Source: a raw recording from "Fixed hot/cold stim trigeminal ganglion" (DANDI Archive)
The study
The authors use two-photon calcium imaging in larval zebrafish while flowing water is warmed and cooled in a fixed sequence. They target the trigeminal ganglion, which holds the head's somatosensory neurons; the study description also names the lateral hypothalamus.

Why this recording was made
It is one of many, several planes per fish, each with its own run of the sequence. It was not chosen for what it shows and may be uneventful. Fish 50, 5 days post fertilisation, nac -/-; Elavl3-H2B:GCaMP6s (nuclear calcium indicator in neurons, brighter as calcium rises). The file name says 'vglut', possibly an unlisted second label. Single plane (index 5), one grey panel, aimed at the trigeminal ganglion; neighbouring brain and ganglia may be in view, and nothing is labelled. 0-1073 s in 198 frames, each averaging 5.4 s, so faster changes are blurred; 0.434 µm per pixel, field about 167 µm. Fixed contrast, no motion or bleaching correction; shifts sideways or in depth can mimic activity. Water: 25 °C at start; 19.6 at 80 s; 25.5 at 118 s; 30.7 at 175 s; 29.3 at 198 s; 33.6 at 228 s; about 32 to 321 s; 19.5 at 417 s; 18.6 at 499 s; about 25 from 546 to 629 s; about 32 from 663 to 734 s; 24.5 at 872 s; about 19 from 923 to 972 s; 28.6 at 1027 s; 26.0 at 1054 s; 30.7 at end.

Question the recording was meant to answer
Does fluorescence of individual nuclei change with water temperature, and if so, which nuclei, when, and during warming, cooling or steady periods?

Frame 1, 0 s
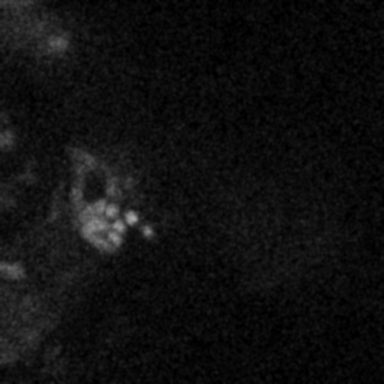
A compact cluster of neuronal nuclei, probably the trigeminal ganglion, sits at rest in 25 °C water. Its position beside fainter labelled tissue that is probably brain fits that identity, although a neighbouring cranial ganglion such as the anterior lateral line is possible. The cluster spans about 20 µm and holds perhaps a dozen or so tightly packed nuclei, several resolved at roughly 5 µm, with two brighter ones lying separately to one side. Dimmer tissue rings an unlabelled space next to the cluster, which could be a vessel or non-neuronal tissue.

Trigeminal neurons send one branch into the skin of the head, where free endings detect touch, chemicals and temperature, and another into the hindbrain. In other work, thermosensitive channels, including TRP channels, depolarise subsets of such neurons. Spiking then admits calcium, which reaches the nucleus and brightens H2B:GCaMP6s, slowly enough to outlast the spikes. The cooling and warming sequence will test which neurons respond to absolute temperature, to its direction of change, or not at all.

The nuclei already differ in brightness, but one frame cannot separate ongoing activity from differences in indicator expression or focal depth. This frame therefore serves as the 25 °C reference for each nucleus.

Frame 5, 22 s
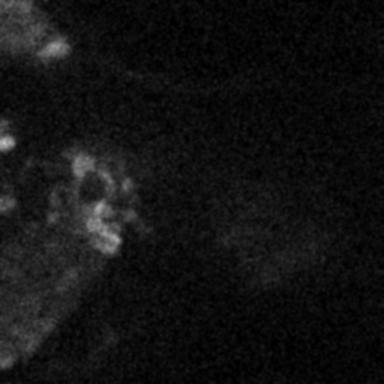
The ganglion is being sampled at a progressively different depth, so these brightness changes cannot be read as a thermal response. The two outlying nuclei dim and blur within about 11 s, and nuclei on the cluster's brain-facing side drop out. Meanwhile, a group emerges at the far end of the unlabelled space, and the neighbouring tissue, probably brain, gains a clear edge. Calcium decay could dim a nucleus, but would not redraw tissue boundaries. The fish or its mounting has probably settled by several micrometres, about a nuclear diameter, bringing different neurons into the plane.

The unlabelled space persists through this shift with labelled cells around it, so it extends in depth, consistent with a vessel or another non-neuronal structure passing beside or through the ganglion.

Activity may be hidden beneath the movement, but none can be assigned to cooling. The 0 s frame no longer serves as a 25 °C reference for each nucleus, because many of those nuclei have left the plane.

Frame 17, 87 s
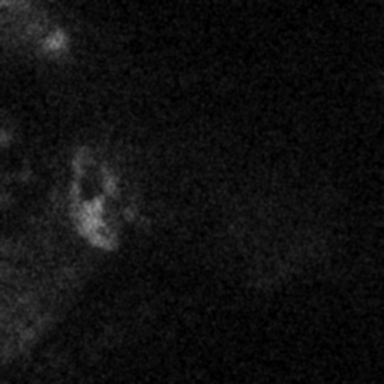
The main cluster of the ganglion shows no clear response to its first cooling, from 25 °C to 19.6 °C at 80 s, but one cell outside it may. Beside the other probable brain tissue, the outer nucleus of a close pair brightens by about a third at 54 s, near 22 °C, and stays brighter to 81 s. That could be cold-driven firing, although the pair also changes shape, so refocusing is possible. In the cluster none of the main nuclei rises steadily; the lower part broadens and loses roughly a fifth of its signal by 76 s, and nuclei on the outer flank fade, suggesting slow drift.

Between 76 and 87 s, around the coldest point, the plane changes again. The separate nuclei toward the brain almost vanish, the probable brain tissue loses its edge, the unlabelled space lengthens between two strips of labelled cells, and the cold candidate dims too. Such widespread loss with reshaped anatomy fits movement in depth better than silencing of neurons. The fish may have moved, or cooling may have shifted the mounting, so displacement could track temperature and mimic a response.

The lower cluster stays relatively bright, but different nuclei are probably in view. Weak cold responses there could be hidden by drift.

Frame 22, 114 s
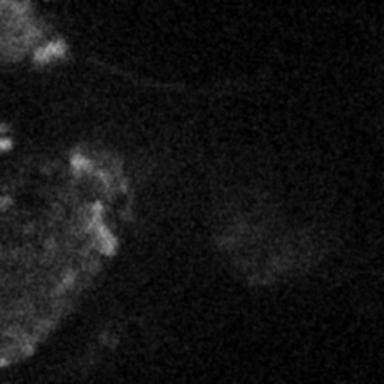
The ganglion and the probable brain beside it move through the focal plane again as the water rewarms from 19.6 °C toward 25.5 °C, so the brightening nuclei are not evidence of warm-sensing neurons. Little changes until about 98 s. Then, mostly between 103 and 114 s, the probable brain regains its sharp edge, nuclei on the ganglion's brain-facing side reappear, and the broad lower cluster narrows to a strip while a group at the far end of the unlabelled space brightens. A faint thin arc, perhaps skin, and a diffuse mass outside the ganglion emerge too. The mass is probably the out-of-focus end of a second cranial ganglion: other planes of this fish show a packed ganglion about 50 µm across at that place. In larval zebrafish the trigeminal and anterior lateral line ganglia lie close together between eye and ear (PMC10423815), so which of the two is trigeminal is unsettled.

The brain edge and these nuclei were lost just after the coldest point, so their return suggests that the displacement reverses. This strengthens the idea that it tracks temperature, probably through thermal expansion of the mounting, although one cycle cannot exclude fish movement. A real response in the far-end group could be hidden within it.

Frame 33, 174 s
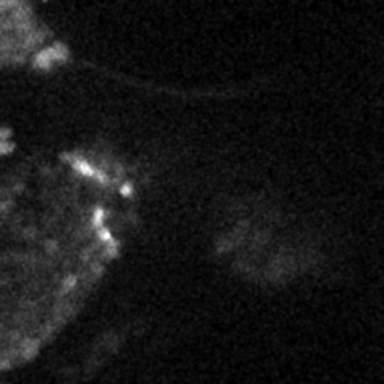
Several neurons in the ganglion brighten strongly late in the warming to 30.7 °C, the first convincing thermal response here. Until 142 s, with the water near 25 °C, the nuclei change little. From about 158 s, once the water passes 28–29 °C, two nuclei beside the unlabelled space, part of the far-end group and a separate round nucleus about 5 µm across on the outer flank all brighten, and most remain bright or brighten further by 174 s. The nucleus just below them barely changes.

The plane shifts around 153 s, then largely returns: the arc, diffuse mass and brain edge at 174 s resemble those at 120–125 s, yet these four are 1.6 to 2.5 times brighter, whereas most other nuclei differ by no more than about a quarter. Such selectivity suggests warmth-driven spiking and calcium entry, probably through heat-sensitive channels, although sharper focus may contribute, since the far-end group also changes shape. Warming and absolute warmth remain inseparable.

The 153 s shift comes about 15 s after the water dipped to 24.7 °C at 138 s, just as the 87 s shift followed the 80 s minimum. Displacement may therefore follow temperature with a lag.

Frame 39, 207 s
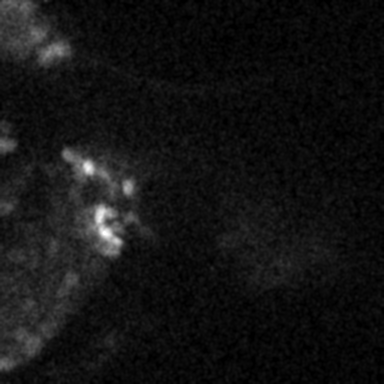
The probable warm-responsive neurons hold their brightness as the water eases from 30.7 °C toward 29.3 °C. From 174 to 191 s the plane is steady, and the two nuclei beside the unlabelled space, the far-end group and the round outer nucleus stay as bright or gain slightly. A response to warming alone should fade over this period, even with the slow nuclear indicator. The plateau therefore fits sustained firing set by absolute warmth better, but it would also appear if sharper focus, rather than calcium, had brightened these nuclei.

From 196 s, and most strongly by 207 s, the ganglion shifts in depth. The arc, diffuse mass and brain edge fade together, while more nuclei emerge around the unlabelled space and form a curved row. The outer nucleus dims and elongates, and the far-end group resolves into separate nuclei. The shift begins near the 198 s temperature minimum, as earlier shifts followed cooling, but it stops well short of the cold position at 87 s, where different nuclei were in view. Neither the dimming nor the new nuclei can be assigned to the renewed warming toward 33.6 °C.

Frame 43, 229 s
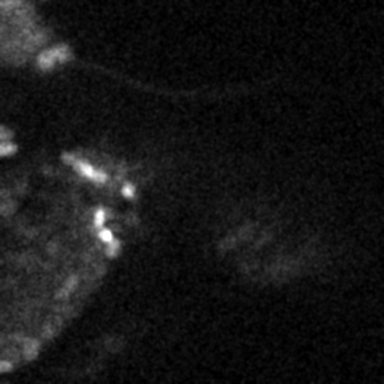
The probable ganglion returns to its earlier depth as the water warms from about 29.3 °C toward 33.6 °C, so most of the renewed brightness cannot be assigned to calcium. Between 218 and 229 s the far-end nuclei merge back into a bar, the outer nucleus becomes round and brighter, and the extra nuclei around the unlabelled space fade. The arc and the diffuse mass, probably a second ganglion, sharpen at the same time, which points to a shared change of focus.

One neuron is more informative. The lower of the two candidate nuclei beside the space brightens modestly from 207 to 218 s, while the curved row of neighbours stays in view and changes little. Warmth-driven spiking is plausible, though a small focal change could do the same. Its core is now at the recording's brightness ceiling, so any further rise would be hidden.

Each displacement so far has trailed a bout of cooling that ended at 80, 138 and 198 s, and reversed after rewarming began. The tissue therefore probably follows water temperature with a lag of about 10–15 s, as slow heating and cooling of the mounting would produce.

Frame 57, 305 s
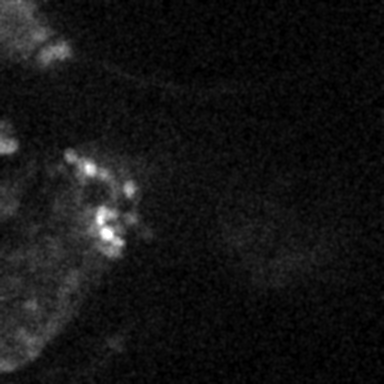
The probable warm neurons stay bright throughout about 75 s near 32 °C. The first 25 s or so are the cleanest evidence, because the plane is nearly steady from 229 to 256 s. The lower candidate beside the unlabelled space is at the brightness ceiling and would hide a modest fade, but the upper candidate and the round outer nucleus, which are largely below it, do not dim. Tonic firing set by absolute warmth would do this, whereas a purely warming-driven response should decay. Strong indicator expression alone fits less well, since these nuclei were less than half as bright at a similar depth in 25 °C water at 120–125 s; cooling will be a further test.

From about 267 s the ganglion drifts gradually in depth toward its 207 s position. The arc and diffuse mass fade, the far-end bar resolves into separate nuclei, the outer nucleus dims and elongates, and extra nuclei emerge around the space. These changes therefore cannot be read as adaptation or recruitment of neurons.

The water eased from 33.6 to 32.1 °C by 258 s and then held, so a lagging thermal shift, continued by slow relaxation of the mounting or fish, is the likely cause.

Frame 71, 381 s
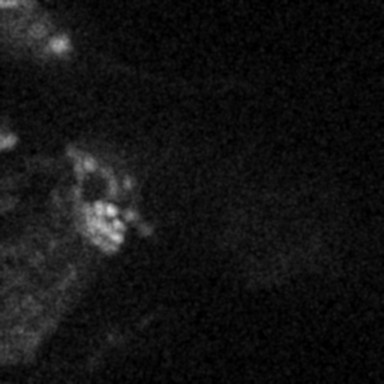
The probable warm neurons stay bright through early cooling and start to dim as the water falls below about 28 °C, before movement ends the test. From 321 s the water cools from about 32 °C, yet both candidate nuclei stay bright through 343 s. The tissue at 354 s closely matches its 305 s depth, and both remain nearly as bright at about 28 °C (interpolated), the temperature near which they began to brighten at 158 s. By 365 s, at about 26 °C and with the surrounding tissue still similar, the upper candidate has lost about a quarter of its signal and the far-end and outer nuclei slightly less, while most other nuclei are unchanged. The lower candidate loses only a little, but it starts at the brightness ceiling. This fits tonic firing above roughly 26–28 °C, blurred by slow nuclear calcium decay, though drift contributes.

By 370 s, and more so by 381 s, the candidates give way to a broad cluster of perhaps a dozen nuclei, while the far-end group and outer nucleus dim and labelled cells ring the unlabelled space. The brain edge softens too, so another level of the ganglion has entered the plane. Cold-activated neurons could be among them but cannot be identified. The tissue is now partway toward its cold position at 87 s, so displacement again follows cooling.

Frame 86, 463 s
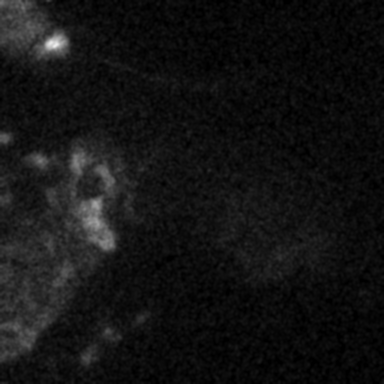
The ganglion's cluster shows no clear cold response as the water falls to 19.5 °C at 417 s and then stays near 19 °C. From 392 to 425 s the broad cluster loses its crisp nuclei, the outer-flank cells disappear and labelled patches emerge beyond the brain edge, so drift in depth explains the dimming better than cooling-induced silencing. The tissue now lies where it was at 87 s, so both coolings displaced it the same way.

By 436 s the cluster has narrowed to a strip whose brightness is constant to 463 s. No nucleus in it brightens progressively, although slow or weak responses could be missed.

The cell beside the other probable brain tissue is a better candidate for cold activation. It brightens at 397–408 s, near 21 °C, dips at 419–425 s, then becomes brighter still from 430 s and remains so. It also brightened near 22 °C in the first cooling. Changes in its shape still permit refocusing, but the nearby strip does not share the later rise.

A nucleus between the ganglion and the brain also emerges from about 446 s and has roughly doubled by 463 s. The arc clears only slightly, so this could be delayed firing in the cold or a small drift.

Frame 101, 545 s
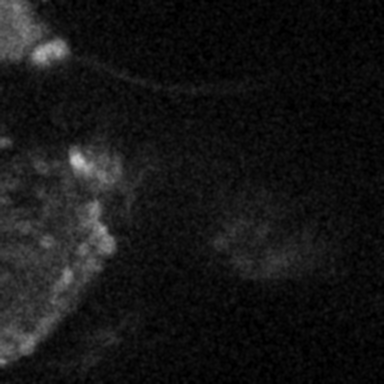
The ganglion's cluster stays quiet through the end of the cold hold, then moves in depth as the water rewarms from 18.6 °C at 499 s toward 25 °C. From 463 to 490 s the lower strip and the nuclei ringing the unlabelled space barely change, so sustained cold recruits no obvious neuron there.

The cold candidate beside the other probable brain tissue peaks at 468–474 s, then loses about 40% by 501 s, mostly before rewarming starts and while the strip is constant. The water is steady then, so this looks like fluctuating or adapting activity during cold rather than a switch-off by warming. It falls further by 523 s as the water passes 21 °C, and by 534–545 s the site resolves into two nuclei, so refocusing contributes to the later loss. The nucleus between ganglion and brain peaks at about 480–490 s and fades by 523 s, also starting in steady cold.

Between 517 and 545 s, the ring closes over the unlabelled space and one far-end nucleus brightens strongly. The arc, diffuse mass and brain edge sharpen together, so warmth activation cannot be assigned. The space is therefore shallower here than I implied at 22 s. A similar shift accompanied rewarming at 114 s, which supports displacement linked to rewarming, alongside slow drift.

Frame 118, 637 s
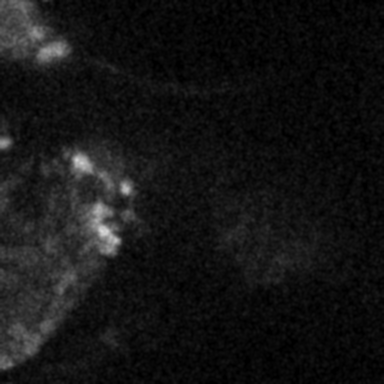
The probable ganglion moves back through depth while the water holds near 25 °C, so its brightening neurons need no thermal drive. Little changes until about 577 s. Between 577 and 605 s a round nucleus on the outer flank emerges and two nuclei beside the unlabelled space brighten modestly, while neurons along the brain's edge fade. The arc and diffuse mass also weaken, and by 637 s the space is again ringed by distinct nuclei. This gradual exchange fits slow relaxation of the fish or mounting better than coordinated firing.

These are probably the same nuclei I called warm-responsive at 174 s, now seen at 25 °C. The upper candidate and outer nucleus regain only about half to two thirds of their 174–191 s brightness, and the lower about three quarters. Focus and resting indicator signal therefore explain part of the earlier brightness, but not all of it.

The outer nucleus and far-end nucleus gain about a third more between 621 and 637 s, as the water warms to 27 °C with the surrounding tissue little changed. Early heat-driven firing is plausible. The coming warm hold will be more useful if this plane stays steady.

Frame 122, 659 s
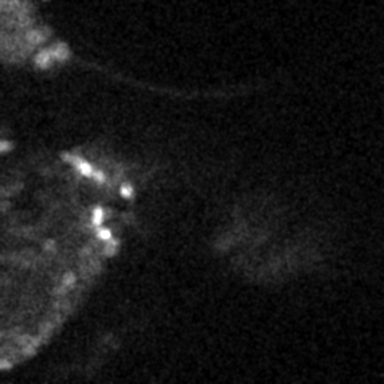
Several probable trigeminal neurons brighten again during warming from 25 °C toward about 32 °C, much as they did in the 174 s warming, and this is the strongest evidence yet for heat-driven firing. The two candidate nuclei beside the unlabelled space, the far-end group and the round outer nucleus gain signal stepwise from 643 s, at about 28 °C. Up to 654 s the arc, the diffuse mass and the texture of the probable brain stay close to their state at 626–632 s. Over that interval the upper candidate and far-end nucleus roughly double, and the outer nucleus gains about half. The lower candidate rises by at least a third before reaching the brightness ceiling. The nucleus just below it gains less than a tenth, and the typical nucleus elsewhere does not change. Selectivity at nearly constant depth, repeated on a second warming near the same temperature, fits heat-driven spiking and nuclear calcium entry.

Focus then changes more. By 659 s the far-end nucleus has lengthened into a bar, the upper candidate narrows, and the arc, diffuse mass and two nuclei in the other probable brain tissue are clearer, so the last step is partly confounded. Whether the nuclei stay bright through the warm hold will help separate absolute warmth from warming.

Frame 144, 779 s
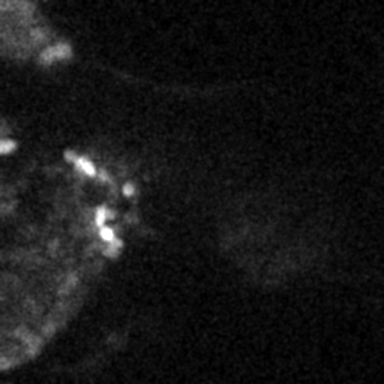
Several neurons in the probable ganglion hold most of their brightness through about 70 s near 32 °C, as they did in the earlier warm hold. Both candidate nuclei beside the unlabelled space and the far-end group sit at or near the brightness ceiling, so modest adaptation in them would be hidden. The round outer nucleus, which mostly stays below the ceiling, loses only about a tenth between 681 and 757 s, while the diffuse mass weakens similarly. A purely warming-driven response should decay much further. The plateau therefore fits tonic firing set by absolute warmth, and expression alone is unlikely, because most of these nuclei were far dimmer at a similar depth before this warming.

Cooling begins after 734 s, yet these nuclei remain bright at 757 s. By 779 s, at about 29 °C (interpolated), the round outer nucleus has dimmed further while the lower candidate stays at the ceiling. Reduced warm drive could dim that neuron selectively, but the arc and diffuse mass also fade and a small nucleus emerges beside the upper candidate, so renewed drift in depth is at least as likely. Persistence this early in cooling is expected of warmth-driven firing, because the water is still above the 26–28 °C at which the nuclei dimmed before.

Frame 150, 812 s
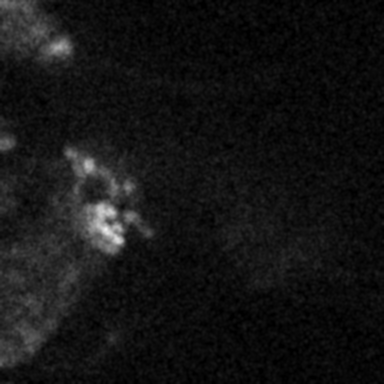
The candidate warm neurons lose their brightness as the water cools from about 29 °C to about 26 °C (interpolated), much as they did in the first long cooling, though the ganglion is also moving through depth. From 795 s, at 27.5 °C, to 806–812 s, at about 26 °C, the upper candidate and far-end nucleus lose about a fifth to a quarter and the outer nucleus more than a third, while the typical nucleus elsewhere loses under a tenth. The lower candidate, still at the ceiling at 795 s, is little brighter than its neighbours by 812 s, and the nuclei just below it dim less. Loss of heat-driven firing would be this selective. At 354–365 s the same nuclei faded over the same range, 28 to 26 °C, which supports absolute temperature as the cause.

Movement prevents a cleaner reading. The far-end bar shrinks to a round nucleus, a broad cluster gradually appears around both candidates, a row emerges on the outer flank, and labelled cells close a ring around the unlabelled space, while the brain edge, arc and diffuse mass weaken together. This exchange also followed the first warm hold at about 26–24 °C, so displacement recurs at a similar temperature too. The newly visible neurons need not be cold-activated.

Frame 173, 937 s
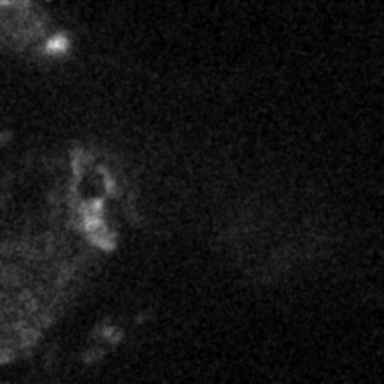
The ganglion's cluster shows no clear sustained cold recruitment as the water falls from about 26 °C (interpolated) to about 19 °C, because it again moves through depth. The broad cluster is fairly steady to 855 s. Between 855 and 893 s its crisp nuclei merge into a narrower strip, the outer-flank cells fade and a group beyond the brain edge emerges. The far-end nucleus fades more gradually. The first cooling to 19.5 °C brought the same exchange, so displacement explains the dimming better than cold silencing.

The cell beside the other probable brain tissue brightens at 899–904 s, near 21.5 °C, and stays brighter and compact to 937 s. It brightened near 21–22 °C in both earlier coolings, which strengthens it as a cold-activated candidate, although its rounder shape and the repeated displacement still permit refocusing.

A brain-facing nucleus beside the unlabelled space flashes on by itself. It rises more than twofold within one 5 s frame at 909 s, peaks at 915 s, when the water is near 20 °C, and decays by 931 s, while its neighbours drift down only slightly. That fast rise and roughly 15 s decay suit a calcium transient from a burst of spikes, but one event cannot establish cold sensitivity.

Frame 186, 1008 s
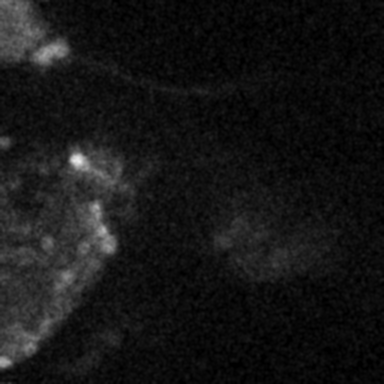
The ganglion's cluster stays quiet through the cold hold, then moves abruptly in depth as the water rewarms. From 937 to 986 s the lower strip and the nuclei ringing the unlabelled space barely change, so steady cold again recruits no obvious neuron there.

The cold candidate beside the other probable brain tissue stays bright through 970 s, begins to fade as warming starts, and has lost about 40% by 986 s, at 21 °C, while the nearby strip has not changed. Cold-driven firing gains support from this. However, the group beyond the brain edge fades too, and by 1008 s the candidate site again shows two nuclei. In the earlier hold the cell had already faded before rewarming, so its firing is not set by temperature alone.

At 997 s, near 25 °C (interpolated), one nucleus on the outer rim of the space brightens alone to nearly twice its level while the strip holds steady, and it has mostly fallen back by 1002 s. A brief calcium rise, perhaps evoked by the fast warming, is likely, but it appears once.

By 1008 s the far-end nucleus, brain edge, arc and diffuse mass sharpen together as the ring breaks up. This repeats the 114 s and 545 s shifts, strengthening the link between rewarming and displacement, so the far-end brightening is not evidence of heat activation.

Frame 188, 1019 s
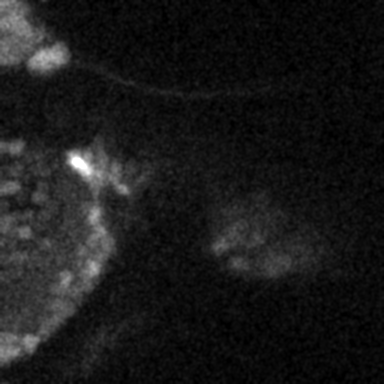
The probable ganglion keeps moving through depth as the water warms from about 27.5 °C to 28.5 °C (interpolated), so its brightest neurons still cannot be called heat-activated. The far-end nucleus brightens to the recording's ceiling by 1013 s and by 1019 s becomes a bar about 10 µm long, probably because a neighbouring nucleus joins it in focus. A small nucleus also emerges on the outer flank. A similar bar formed during the 659 s warming, so heat-driven spiking in this group remains plausible. However, at a similar depth in 25 °C water, at 550–555 s, this nucleus was already bright, so much of its signal here needs no warmth.

Other cells show the displacement. The paired nuclei at the brain's edge lose definition while another appears farther along that edge, new nuclei emerge inside the probable brain, and the arc sharpens. Such opposite changes fit different cells entering the plane better than a shared thermal drive.

The diffuse mass now resolves into several patches in two lobes, as expected of the end of a second neuronal ganglion approaching focus. Its sharpening together with the arc favours displacement over a calcium response.

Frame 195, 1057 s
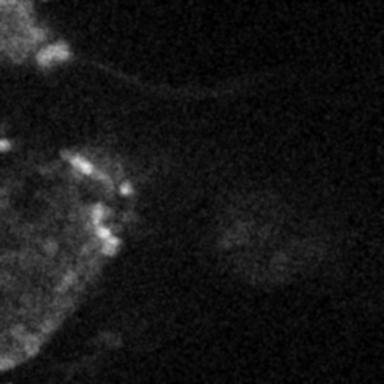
Neurons in the probable ganglion brighten while the water cools from 28.6 °C at 1027 s to 26.0 °C at 1054 s, the opposite of what a warm response predicts. Through 1035 s the ganglion barely changes, and the far-end bar stays bright, at the ceiling, across the switch to cooling. From 1046 to 1057 s, nuclei at the sites of the two candidates beside the unlabelled space brighten stepwise and sharpen, and the outer nucleus becomes rounder.

Cold activation is a weaker explanation than displacement, because nuclei inside the probable brain and the diffuse mass fade together while a different bright nucleus appears at the brain's margin. The same candidates reappeared during the 25 °C hold at 577–605 s, so depth alone can reveal them. Their brightness is still informative: at 1052–1057 s the surroundings closely match those at 654–659 s, when the water was 30–31 °C, yet the upper candidate is about 40% dimmer and the lower and outer nuclei at least a quarter dimmer, while other nuclei are slightly brighter. That difference supports a warmth-dependent part of their signal.

The far-end bar thins and dims by 1057 s. Reduced warm drive could contribute, but refocusing is likelier, and the warming just beginning is too recent to judge.

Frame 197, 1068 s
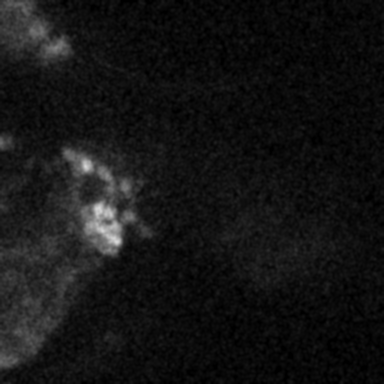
The probable ganglion moves through depth again as the water warms from 26.0 °C toward 30.7 °C, so this last warming reveals no clear thermal response. By 1062 s, and more so by 1068 s, a broad cluster of distinct nuclei fills in around both candidates, cells ring the unlabelled space and a row emerges on the outer flank. Meanwhile the far-end bar shrinks, the outer nucleus dims, and the arc, diffuse mass and brain edge fade together.

The same exchange occurred during cooling at 381 and 812 s. Because the far-end and outer nuclei now dim on warming, and the cluster appears without cooling, depth explains both better than heat-driven or cold-driven spiking. A mechanical response trailing temperature by about 10–15 s reconciles this with the earlier shifts: the tissue is still following the cooling that ended at 1054 s. Drift near steady warmth shows a second cause, probably slow relaxation.

The failure of the outer and far-end nuclei to brighten here does not overturn the selective warm rises at 174 and 643–654 s, which occurred at nearly matched depth. No cold-activated neuron is established within the ganglion.

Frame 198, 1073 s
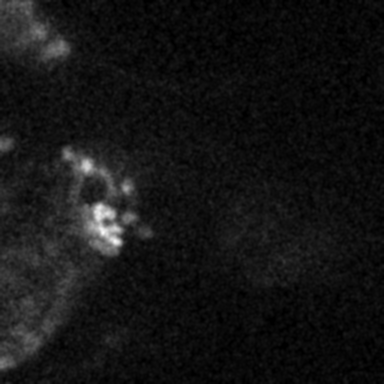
The probable ganglion ends the run with its brightest neurons gaining signal as the water reaches about 30.7 °C, but this single 5 s step cannot establish heat-driven firing. Around both candidate sites, several nuclei sharpen and brighten, while those on the cluster's brain-facing margin dim. The outer-flank nuclei also become crisper, a small nucleus separates beyond the far-end one, and labelled cells along the brain-facing wall of the unlabelled space become clearer as a nucleus on the opposite rim loses definition.

Warmth could recruit some of these neurons, and selective brightening would fit that. However, such mixed gains and losses, with redrawn outlines, fit continued refocusing better, helped perhaps by less movement within this frame than the last. The recording stops before a plateau could show whether any nucleus follows absolute warmth.

Across the run, the upper and lower candidates and the outer nucleus are probable warm responders, because they were brighter in warm than in 25–26 °C water when the surrounding tissue matched. The far-end group is a weaker case, since depth alone makes it bright. No cold tuning is demonstrated in the ganglion, because movement in depth accompanied every cooling.

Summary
Trigeminal sensory neurons carry temperature signals from the head skin to the hindbrain. Spiking admits calcium, which H2B:GCaMP6s reports slowly in their nuclei. Here a compact cluster, probably this ganglion, lies beside probable brain and surrounds an unlabelled space. A diffuse mass farther out is the edge of a second cranial ganglion, about 50 µm across in other planes of this fish, so which one is trigeminal is not certain.

The ganglion moved repeatedly through depth, exchanging the neurons in view. The movement trailed water temperature by roughly 11–16 s and returned to similar positions in each warm and cold period, with slower drift at steady temperature (267–305 s, 577–637 s). Another plane of this fish moves in the same way, so warming or cooling of the mounting is a likely cause.

Despite this, two nuclei beside the space, a round outer nucleus and a far-end group brightened in both main warmings (158–174 s, 643–659 s), stayed bright near 32 °C, and dimmed as the water fell from about 28 to 26 °C (354–365 s, 795–812 s). Tonic, heat-driven firing fits best. The ganglion's lower strip showed no clear change during the steady cold holds (436–490 s, 937–970 s).

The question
Yes, probably, for a few nuclei and for warmth. The best comparison is 626–632 s (26 °C) with 648–654 s (29.5 °C), when the surrounding tissue hardly moved: the upper nucleus and far-end nucleus roughly doubled, the outer nucleus gained half, the lower gained at least a third, and the typical other nucleus did not change. At 1052–1057 s, back at 26 °C with similar surroundings, the upper nucleus was about 40% dimmer than at 654–659 s and the lower and outer at least a quarter dimmer. The upper and outer nuclei held while the water eased from 30.7 to 29.8 °C (174–191 s), which favours absolute warmth over warming. Three of these nuclei reach the recording's brightness ceiling in the warm holds, so adaptation in them cannot be judged. The far-end group is less secure, because depth alone made it bright at 25 °C (545–577 s). In another plane of this fish, neurons beside the brain edge also stayed two to three times brighter through both warm holds, which makes warm neurons here more credible.

No cold-responsive ganglion neuron is established, because every cooling moved the plane. At 1073 s the candidates are bright at 30.7 °C, but the plane differs from the main warm holds, so that frame cannot settle it.

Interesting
1. A cell beside the other probable brain tissue, outside the cluster, brightened near 21–22 °C in all three coolings (54, 397 and 904 s). It may be cold-activated, but it faded by about 40% within the first long hold (474–501 s), before rewarming, so it may fluctuate or adapt. Two cells in the same tissue brightened on cooling in another plane of this fish. Confidence is moderate, because refocusing accompanied each cooling. Volumetric imaging with a calcium-insensitive nuclear label, while varying cold steps, would test this.

2. The ganglion's unlabelled space recurs at several depths, ringed by nuclei, and closes at 545 s. It could be a vessel or an axon bundle, since a nuclear indicator leaves axons dark. I am confident that it is a real structure, but not of its identity. Endothelial and axonal reporters would distinguish these possibilities.

3. Single nuclei brightened in isolation while their neighbours stayed nearly constant: one facing the brain rose within 5 s at 909 s and decayed by 931 s, and one on the space's outer rim rose at 997 s and had mostly fallen by 1002 s. These are probably calcium transients, spontaneous or temperature-evoked. Confidence that they are activity is moderate, and that temperature caused them low, because each appeared once. Faster volumetric imaging over repeated trials, with tail movement recorded, could test what they follow.

